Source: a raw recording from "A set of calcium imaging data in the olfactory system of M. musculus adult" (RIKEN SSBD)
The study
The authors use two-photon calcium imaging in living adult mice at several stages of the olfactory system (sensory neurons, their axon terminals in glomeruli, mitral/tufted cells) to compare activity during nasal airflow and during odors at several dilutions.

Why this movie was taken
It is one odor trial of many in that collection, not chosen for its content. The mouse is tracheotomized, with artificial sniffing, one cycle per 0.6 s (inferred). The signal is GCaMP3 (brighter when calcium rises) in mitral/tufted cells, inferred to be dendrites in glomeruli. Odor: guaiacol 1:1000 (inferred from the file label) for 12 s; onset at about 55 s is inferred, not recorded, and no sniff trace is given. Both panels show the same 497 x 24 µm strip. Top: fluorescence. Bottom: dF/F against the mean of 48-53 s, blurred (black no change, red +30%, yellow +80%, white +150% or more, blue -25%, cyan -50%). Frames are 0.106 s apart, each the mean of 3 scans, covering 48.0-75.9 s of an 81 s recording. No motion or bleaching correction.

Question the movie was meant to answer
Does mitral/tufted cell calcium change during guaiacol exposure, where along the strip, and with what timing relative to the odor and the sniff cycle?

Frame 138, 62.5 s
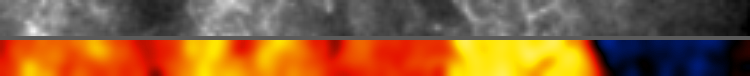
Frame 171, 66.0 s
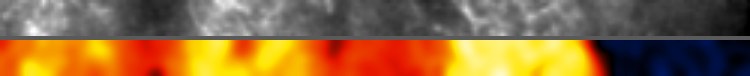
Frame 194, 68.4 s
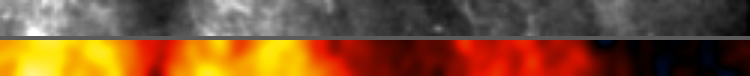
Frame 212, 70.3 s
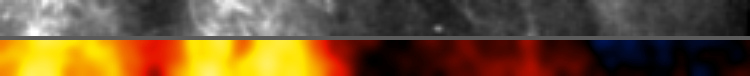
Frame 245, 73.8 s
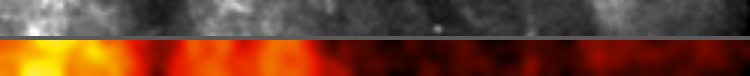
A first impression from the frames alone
Two glomeruli that pulse together during guaiacol split at odor offset: one collapses and rebounds, the other simply fades. Seen: for twenty sniffs both compartments peak together. After the last full pulse (67.0 s) the mid-strip tufts fall from about 100% to 31% by 67.8 s, below every trough during odor (about 50% or more). They then climb to about 92% by 69.8 s. The stretch beyond the gap makes one small extra bump near 67.5 s and then decays without rebound. Inference: a fall below the odor-period troughs followed by recovery suggests a brief active inhibition or input failure at offset, then a second drive present only in the mid-strip glomerulus. Candidates are off-excitation, release from lateral inhibition, or recovery of sensory neurons from depolarization block as concentration falls. Matched on-responses would then hide different receptor or circuit dynamics.

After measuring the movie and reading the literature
Smell ends: one glomerulus pauses, then fires out-of-step
In four of four repeats in one imaging field, when a 12-second guaiacol odor ended, one mouse olfactory glomerulus that had pulsed with every sniff lost most of one pulse and then brightened again for seconds with its sniff rhythm shifted by nearly half a cycle, while a neighbour that had pulsed with it faded; the cause is untested.

The cause of this event could not be tested: there is no odor or airflow trace, no sensory axon imaging, and no blank or dilution. What follows rests on four repeats of one condition in one field, and one glomerulus.

During guaiacol, two stretches of mitral/tufted dendrites, G2 (mid-strip) and G4 (beyond a gap), pulse on every sniff, G2 leading by about 25 ms. When the odor ends they part. In the main movie G2 falls from 1.74 to 0.56, under its odor floor of 0.94, then climbs to 1.60 two seconds later; G4 adds one shoulder and fades. The first reader saw this correctly, although their percentages depend on display scaling.

It recurs in 4 of 4 trials at 12.26-12.36 s after onset and in 56 of 56 G2 blocks, and is present without gamma inversion and in the colour panel. On and rebound maps match (0.90-0.94) and landmarks move no more than about 1 um. Subtracting dim from bright pixels preserves it. Frames are three-scan means with light smoothing; at 0.106 s against a 0.6 s sniff this cannot create a two-second rebound or a quarter-second phase shift, but it limits finer timing. The excerpt ends at 75.9 s, before full decay.

The interpretation needs three corrections. First, active inhibition is not required: G2's between-sniff decay predicts 0.34-0.38 if input simply stopped, lower than the 0.50-0.61 seen. Second, the later drive is not unique to G2: G1 steps up at the same time, and R's airflow pulses exceed their pre-odor size. Third, the returning signal is not the old one resumed. G2 is near R's phase in 60 of 60 odor cycles but more than 150 ms away in 10 of 12 early and 32 of 32 later cycles.

Several measurements temper this. The shifted rhythm is about a third of the odor-period amplitude; R runs about 45 ms early during odor; G4 drifts about 100 ms; and G1 already pulses opposite R in 58 of 60 cycles during odor, so the late phase itself is not special to odor removal.

I infer an on-drive followed by a separate after-drive. Lingering odorant on recovering sensory neurons is my leading account; clean inhalations flushing residue would make the phase ordinary; release from bulb inhibition is the main alternative.

The nearest paper opened reports occasional mitral off-responses; juxtaglomerular OFF and rebound cells are also known. What is left is the pause and phase-shifted return of an excited glomerulus. The source paper was not readable, and its Figure 5 or S5 may plot these trials.

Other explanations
1. Bulb off-response (release from lateral inhibition, mitral rebound), about 0.35. For: G1 steps up (0.99-1.09 to 1.27-1.39); R pulses go from about 0.15 to 0.29, above the pre-odor 0.20; OFF and rebound cells are known. Against: G2 was excited, not suppressed; airflow alone drives it weakly (0.07) at a different phase.
2. Residual odor flushed by each clean inhalation, about 0.3, overlapping the peripheral account: an ordinary reason for a near-tonic signal with opposite phase. Against as a full account: it does not alone explain the dip, and G1 already peaks opposite R in 58 of 60 cycles while odor is on. Not excluded.
3. Lateral inhibition helping the dip, about 0.2. For: G1 steps up then; G3 is higher in 3 of 4 trials. Against: G3 is lower in trial 17 (0.63 vs 0.80); passive decay is enough.
4. Valve artefact or second puff, about 0.07. Against: G4, most strongly driven, does not re-rise. A weak puff reaching only sensitive glomeruli cannot be excluded.
5. Motion, focus, saturation, display: under 0.02. Saturated G2 pixels at most 0.33%.
6. Linear mix of G1, G4 and R: predicts 1.09-1.19 at dip and 0.97-1.08 at rebound; observed 0.67-0.77 and 1.35-1.46; rejected.
7. Two overlapping glomeruli, about 0.05: maps match; shifted phase in 56 of 56 blocks.

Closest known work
Nearest opened: PMC4219419 (keyword passages): mitral cells occasionally show off-responses (citing Davison and Katz 2007, Kato 2012); none in almost 1000 external tufted cell-odor pairs. Same: off-responses in bulb output. Left as new: an excited glomerulus that pauses about one sniff and returns at a shifted sniff phase; the passages describe neither.
PMC3578271 (passages): juxtaglomerular OFF responses locked to odor end; rebound after inhibition in 4 of 7 neurons. Differs: cell bodies of juxtaglomerular neurons, rebound follows inhibition.
PMC6397952 (passages): a subset of mitral/tufted cells signals concentration decrements within one sniff. Differs: spikes, concentration steps, no phase shift described.
PMC6597857, PMC5719977, PMC8127944, PMC11908152, PMC7335155, PMC6175855, PMC8369031 (keyword passages only): nothing matching in what was returned; PMC8127944 mentions excitatory rebound in tufted cells after inhibition.
PMC5179112, PMC3432043 (abstracts only): respiration gating; background.

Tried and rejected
Rejected: motion or focus; neuropil bleed (bright-minus-dim pixels); linear mix of neighbours; two glomeruli in G2; gamma, colour-map and saturation effects; decay-kinetics delay as the cause of the phase shift (deconvolved drive: +17 to +21 ms in odor, -256 to -268 ms later); chance phase (32 of 32 cycles; off-frequency amplitude at most 0.018); changed timing of R as the cause (returns to within 5 ms of baseline). Also rejected: that active inhibition is needed for the dip, and that only the mid-strip glomerulus gains drive at offset (G1 steps up).
Against or limiting my reading: 2 of 12 cycles at +13.2 to 15 s are not shifted, when modulation is small; R's own phase is about 45 ms early during odor; G4 also drifts about 100 ms; G1 shows the opposite phase during odor; G3 is inconsistent at the dip. 
Not runnable: blank, dilution, odor trace, airflow trace, axon imaging, raw 28 Hz data. Ten searches gave no direct precedent.

